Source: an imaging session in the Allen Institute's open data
# Visual interneurons track how long an image has been away, even in a mouse that earns no reward

This mouse could earn water by licking whenever a picture changed. It earned none in 349 chances, and one lick was registered in the whole hour. It ran for 3.5% of the time and otherwise sat, fidgeting now and then.

The inhibitory neurons of its primary visual cortex followed the pictures closely all the same. They answered a returning image twice as strongly after two minutes away as after ten seconds. Two thirds of them ramped up when a flash was left out, on a schedule that depended on the picture just seen. And a body twitch lasting under half a second moved them more than the average picture did. The session shows how much history and context this circuit carries without earned reward.

## The circuit and the experiment

Cortical interneurons fall into a few families, known from other work. Parvalbumin cells inhibit the cell bodies of excitatory neurons, and somatostatin cells inhibit their dendrites. VIP cells mainly inhibit other interneurons, especially somatostatin cells, which inhibit them in return. Layer 1 has its own interneurons, which sit among long-range inputs. Here all families could carry the calcium indicator jGCaMP8s, and nothing tells them apart, so any family name attached to a response below is a guess.

The recording holds 493 cell bodies in eight planes, from 24 to 272 µm deep, spanning layer 1 and layer 2/3. Each was sampled about 11 times a second. Response sizes are fluorescence changes as a percentage of a cell's baseline, and they do not translate directly into spikes.

One of eight natural images was flashed for 0.25 s every 0.75 s and repeated until another replaced it. There were 354 such changes, and 203 flashes were omitted. Five minutes of grey screen came before and after, and a short film closed the session. In this protocol the eight images are a second set, introduced after training on another. By this stage they should no longer be wholly new, though the mouse's exact exposure is not recorded here.

Five free drops of water at the start drew no registered licks, so a faulty lick sensor cannot be excluded. Either way, no water was delivered after the first minute. The mouse did notice some changes. When it was sitting still, it jerked the running wheel after 13% of changes, against 5% of repeats (p < 0.001) and 3% of omissions.

## 1. An image leaves a trace that lasts a minute or two

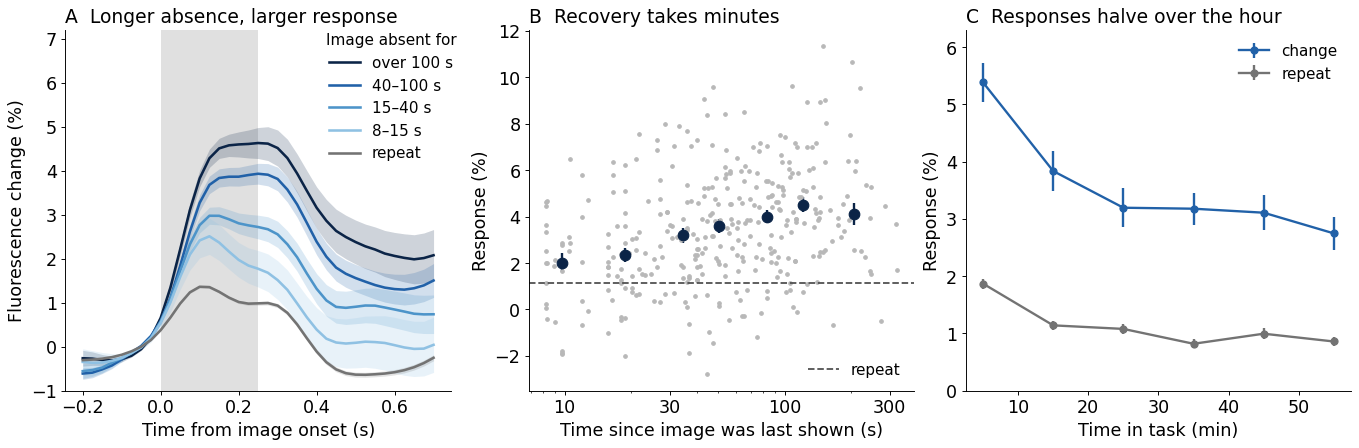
*Mean responses of all 493 cells. The grey band marks the image; shading and bars are standard errors across trials. Each small dot in B is one image change.*

A change of image excited 373 cells (76%) more than a repeat did, and no cell significantly less. About half of all cells still showed this when all the glow from surrounding tissue was subtracted. The population rose by 3.6% for a change and 1.1% for a repeat, though in estimated spiking the ratio was nearer 1.6. Most of that advantage was gone by the second flash.

The loss was quick, but recovery was slow. An image that had been away for 8–15 s evoked 2.0%. After 15–40 s it evoked 2.8%, after 40–100 s 3.8%, and after longer absences 4.4%. Each doubling of the absence added about 0.6 percentage points, with signs of levelling off near two minutes. The effect was spread thinly across the population: 85% of cells leaned this way, a few dozen significantly, and none significantly the other way.

The trace belonged to the particular image, because other pictures kept flashing throughout its absence. It remained after allowing for image identity, the preceding image, time in the session, ongoing activity and movement, and none of 2,000 shuffles matched it. It was about equally strong in the two halves of the hour. On the 137 changes with a motionless wheel, responses still grew from 2.0% to 3.7%. With the same allowances, it even held among absences longer than a minute (p = 0.008), far beyond the decay time of the indicator.

By contrast, it made no detectable difference whether the outgoing image had run for 10 flash cycles or up to 30 (correlation 0.04). Over this range, the cells reflected the freshness of the incoming picture more than the length of the run it interrupted.

The later part of the response was the most sensitive. Long absences beat short ones by a factor of 1.6 at 0.1 s after onset, and by a factor of about three at 0.3 s. The next flash of the same image added no further difference.

The probable mechanism is slowly recovering adaptation in the excitatory neurons or synapses that represent each picture. Interneurons pool many such inputs and would inherit their history. The stronger late effect hints that recurrent cortical activity amplifies it. Stimulus-specific repetition effects lasting minutes are known in monkey visual cortex (Peter et al., 2021, PMC8674536). This session cannot say whether the trace fades with elapsed time or is overwritten by intervening pictures, since the two grow together.

## 2. Image responses halve over the hour

A still slower decline ran underneath (panel C above). The change response fell from 5.4% in the first ten minutes to 2.7% in the last ten, and the repeat response from 1.9% to 0.9%, with most of the loss in the first half hour. Changes therefore kept their roughly threefold advantage in fluorescence while both shrank. Change responses fell at every depth, and the decline remained after allowing for movement and ongoing activity.

Fading of the indicator or drift of the focus is an unlikely explanation. In the 243 cells that responded to both changes and omissions, the change response fell from 5.7% to 3.0%, while the omission response went from 5.3% to 10.1%. The same cells could still produce large signals. That apparent growth of the omission response is itself uncertain, because arousal differed between the two periods.

Cumulative habituation to eight pictures, each shown over 500 times, is the simplest reading. A gradual loss of attention or narrowing of the eyes could also contribute, since the wheel was the only available guide to arousal.

## 3. Two thirds of the interneurons ramp when a flash is missing

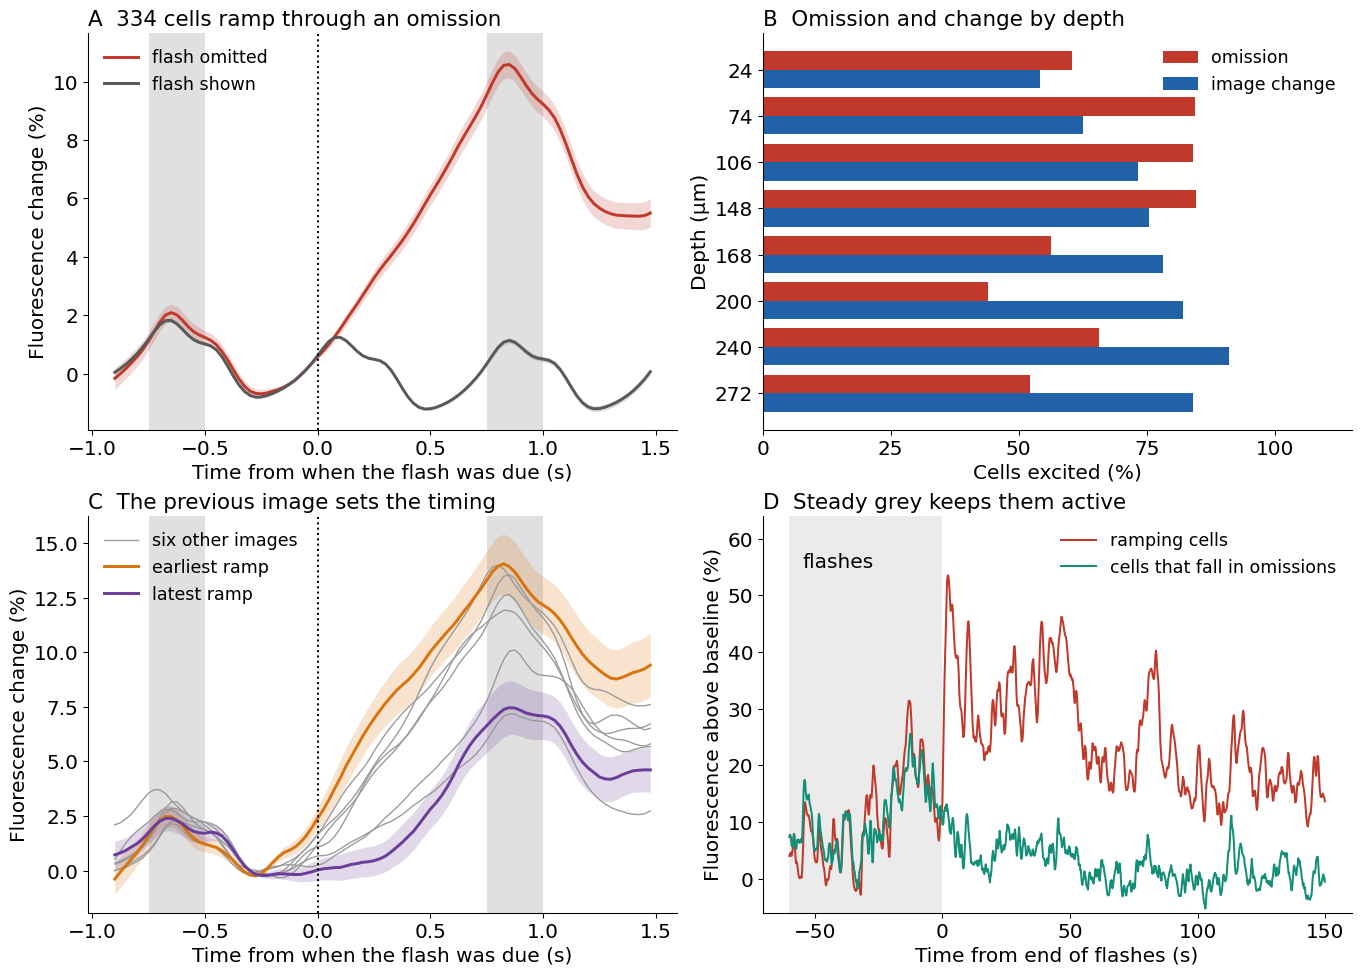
*A, C: means of the ramping cells, with flashes in grey and the missing flash due at the dotted line. B: cells excited significantly more than by a repeated image. D: the single transition from flashes to steady grey.*

When a flash was omitted, 334 cells (68%) climbed through the gap, ending a median 6.5% higher than on ordinary cycles. Another 42 cells (9%) fell; these were cells that the flashes drove strongly. Randomly shifted omission times never yielded more than five ramping cells. Each cell's ramp size was highly repeatable between alternate omissions (correlation 0.96). The ramp persisted on the 84 omissions without wheel movement, and 288 cells kept it when all the surrounding glow was subtracted.

Ramping was concentrated near the border of layers 1 and 2. It involved 84% of cells at 74–148 µm, against 60% at 24 µm and 55% at 168–272 µm. The step at 168 µm coincides with the switch between the microscope's two beams, so optics may contribute. Change responses followed a different gradient across those bands, from 54% at the surface to 71% and then 84% at depth.

A cell's omission response said almost nothing about its extra response to change (correlation −0.04). Half of all cells responded to both, about as many as chance overlap predicts. The two rare events thus do not single out a dedicated set of "surprise" cells.

Omission ramps are a known feature of VIP cells in mice viewing familiar images, and are weak with novel images (Garrett et al., 2020, PMC7043888). Here the second image set evoked the familiar pattern, without any earned reward that day. The upper-layer concentration suits VIP cells, but they are a minority of interneurons. Unless the labelling strongly favoured them, a fraction of 68% implies that other families ramp too.

## 4. The ramp's timing depends on the last picture

A signal reporting a missing flash should begin after the flash fails to arrive. This ramp began about 0.25 s before the flash was due, on ordinary cycles as well as omitted ones (panel A). A real flash cut it short, and an omission let it continue. Cells that climbed most steeply in the ordinary gaps had the largest omission responses (rank correlation 0.69).

The rhythm was identical for all pictures, yet the ramp's timing was not (panel C). After one image, the cells had risen 2% from their trough by 0.04 s before the due time. After another, they reached that level only 0.43 s after it. The early rise depended strongly on the image (p < 0.001), and the pattern across images recurred in both halves of the session (correlation 0.81). The later slope did not differ significantly between images. The rise achieved during the gap ranged from 4.5% to 10.6%. Omission responses of VIP cells have been described as stimulus non-specific (PMC11787536); in this mixed population, the preceding picture changed them about twofold.

When the flashes ended for good, the ramping cells kept climbing for two seconds, by 43 percentage points, while the mouse stayed still (panel D). They then settled on a raised plateau. Over the next several minutes, comparing still periods only, 92% of them were more active than during the last flashes, by a median 11 percentage points. The larger a cell's omission response, the more it gained in steady grey (rank correlation 0.62). Even before the task began, 74% were more active in grey than during the early flashes.

The likely mechanism is release from suppression. Each flash would leave a period of inhibition or withdrawn excitation, whose length depends on the picture, and the cells would then recover towards a higher resting rate. VIP cells are known to be suppressed by high-contrast stimuli (Millman et al., 2020, PMC7591255). Spike recordings in this task also show visual cortical firing ramping without a break through the omitted onset (PMC12094227).

Anticipation is not excluded, because it too would begin early, and the last picture was always the one expected next. Ramps did not, however, grow reliably with the number of preceding repeats. Also, 85% of ramping cells were more active during the film than during the last flashes, so not all visual stimulation holds them down. Repeated flashes may be especially suppressive, or the film may simply have roused the mouse.

## 5. A twitch recruits nearly every interneuron

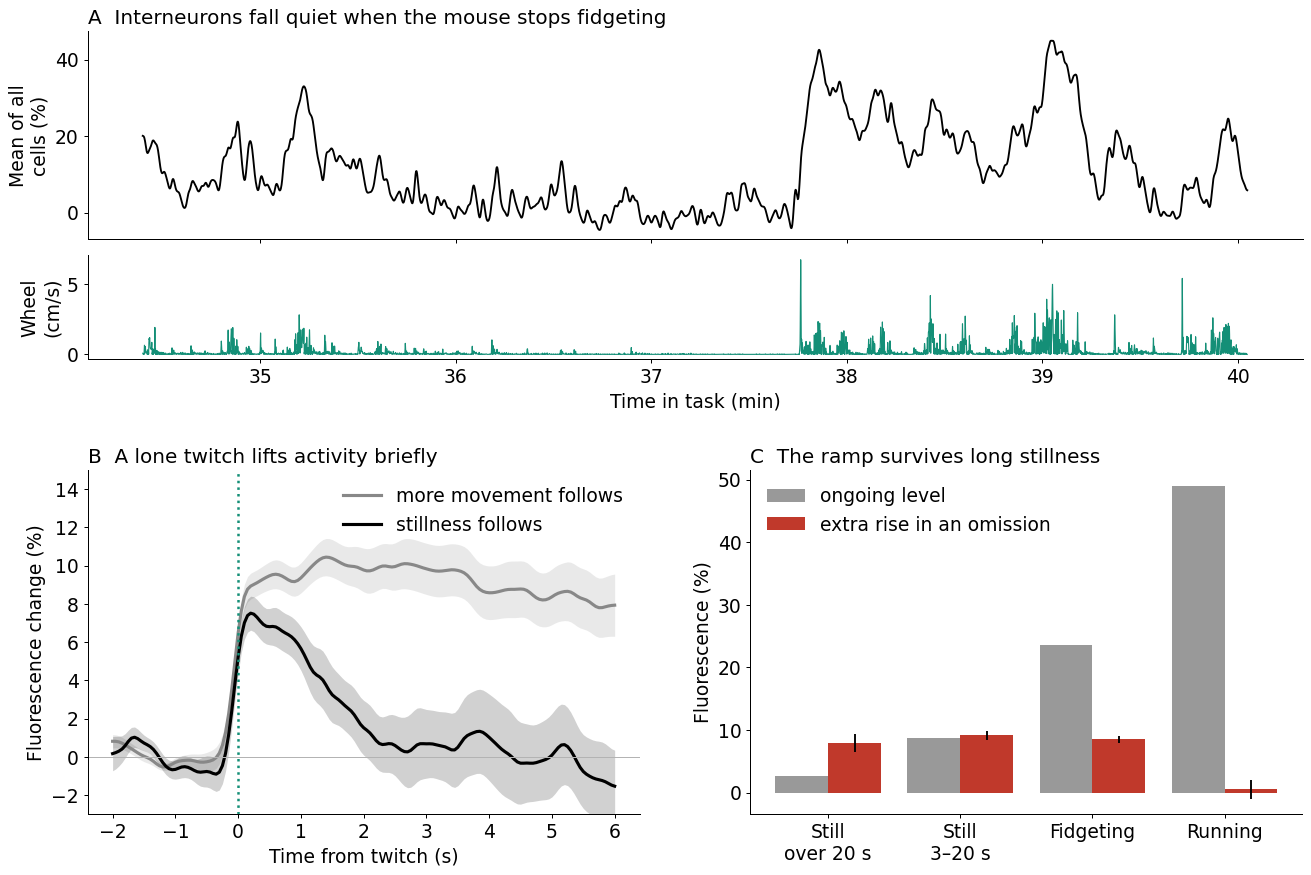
*A: a stretch containing the longest still period. B: the mean of all cells around twitches followed within six seconds by more movement (56) or by stillness (19). C: ramping cells in four behavioural states; running includes only eight omissions. Shading and bars are standard errors.*

The largest signal in the population followed the animal's body. One shared fluctuation accounted for 46% of the second-to-second variance (34% with all surrounding glow subtracted) and moved virtually all cells in the same direction. Mean activity followed recent wheel movement with a correlation of 0.79, against at most 0.22 when the records were shifted in time. The population sat 3% above baseline after 20 s of stillness, 21% during fidgeting and 41% during running.

Very little movement was needed. Twitches out of stillness, away from any change or omission, typically lasted under half a second and moved the wheel about a centimetre. They excited 455 cells (92%) and suppressed almost none. The mean rise was 7.8%, about twice the response to an image change, and it began with or just before the movement. After a lone twitch it halved in about 1.5 s and was gone by about 3 s. Three quarters of twitches were followed by more fidgeting, and then activity stayed high for at least six seconds. Displacement of the brain would be expected to brighten some cells and dim others, unlike this one-sided rise, which outlasted the movement. With all surrounding glow subtracted, 406 cells still rose.

The omission ramp rode on top of these swings almost unchanged. It measured 8.5% during fidgeting, 9.2% after brief stillness and 7.9% after more than 20 s of stillness, although the ongoing level of those cells differed about ninefold. Only during running did it vanish (0.5 ± 1.5%). That result rests on eight omissions, and may reflect a ceiling in firing or in the indicator. Picture information also survived stillness. The population's rise to a single repeated flash identified the image about 50% of the time in the longest pauses and 60% during fidgeting, where chance is 12.5%.

A twitch probably marks a burst of arousal, carried by acetylcholine, noradrenaline or movement-related input. The uniformity is unexpected, however. Identified interneuron types have opposite state preferences, with some parvalbumin and somatostatin types most active in quiet, synchronized states (Bugeon et al., 2022, PMC9279161). Almost no such opposing group appeared during the flashes. Ongoing visual stimulation may be one reason, since running excites all three major families when images are present (Pakan et al., 2016, PMC5030095). In keeping with this, similar twitches in front of the steady grey screen raised the population by only 3.5%, exciting 222 cells and suppressing 11.

## 6. Deeper cells respond in two waves

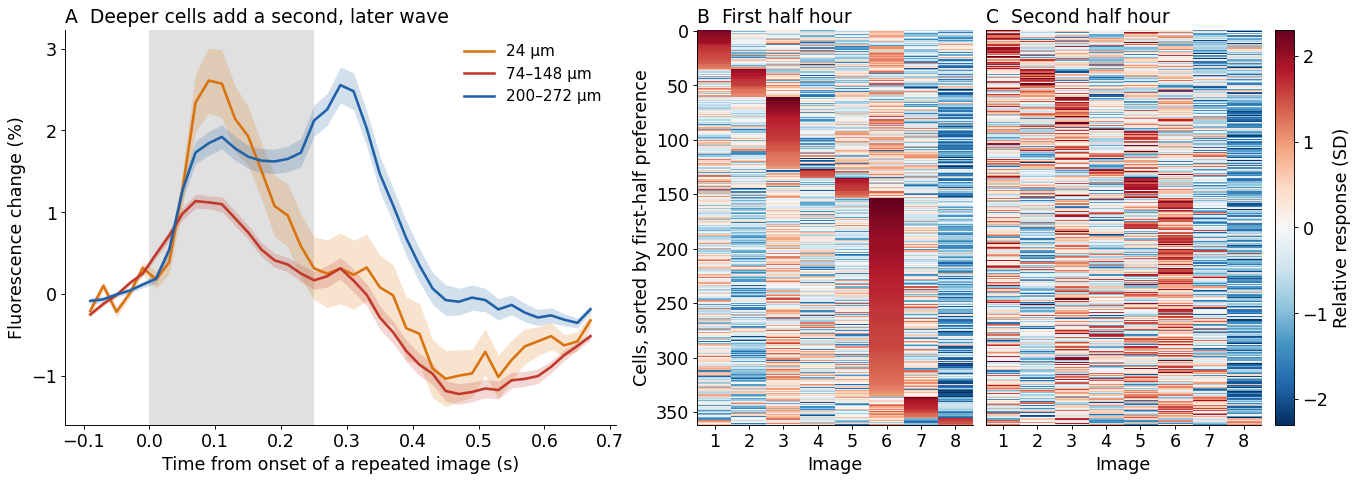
*A: responses to repeated images, with standard errors across cells. B, C: image preferences of the 362 selective cells, in the same order in both panels.*

Image responses began within roughly 50 ms. At 24 µm the cells gave one brief pulse, peaking near 0.09 s and largely over before the picture disappeared. Cells at 200–272 µm gave a similar early pulse, and then a second wave carried them to a higher peak at 0.29 s. A late rise occurred in 43% of these deeper cells, against 15% of cells at 148 µm or above.

The second wave began just as the picture was ending. With only one flash duration, a delayed response to onset cannot be cleanly separated from a fast response to offset. Slower offset responses were rare: between 50 and 175 ms after the picture disappeared, 18 cells rose while 406 fell. The upper planes reached their minimum about 0.2 s after offset, and the next ramp grew out of that trough.

One guess is that the late wave includes somatostatin cells, whose excitatory inputs are known to strengthen during sustained firing. Their inhibition of upper-layer VIP cells could produce the trough. The order of events fits, but this recording does not test the connection.

## 7. Preferences are shared and drift modestly

Responses differed between images in 362 cells (73%), including about two thirds of the ramping cells. Preferences were lopsided. Over the whole hour, one picture was the favourite of 133 cells and another of only three. Such a common bias is expected if interneurons sum the activity of many neighbours viewing the same patch of the scene.

A typical selective cell's profile across the eight images correlated at 0.72 between the first and second half hours. Random divisions of the same trials gave 0.78, so there was a small but real shift (p < 0.05). The favourite image stayed the same in 44% of cells, against 52% for random divisions; most apparent switching was therefore measurement noise. One shift was shared, however. The response to the most effective picture fell from 3.5% to 2.0%, and the number of cells favouring it from about 180 to about 80, while some weaker pictures lost almost nothing.

Population patterns from the first half hour still identified 97% of repeated flashes in the second. Much of that signal lingered from earlier flashes of the same picture: the grey gap before a flash gave 92%, and the rise to a single flash about 50%. Habituation seems to have weakened the inputs unevenly while preserving the broad pattern, and slight focal drift could explain part of the remaining shift.

## What this adds up to

In this one mouse, an interneuron's activity depended on which picture was present, how long that picture had been absent, how long ago the last flash ended and whether the body had just moved. None of these required an earned reward. Change and omission signals of this kind are often read as evidence of prediction. Here much of their behaviour fits two simpler recoveries: one from suppression, over a second or two, and one from image-specific adaptation, over a minute or two. Whether a mouse working for water adds something further cannot be learned from this session alone.

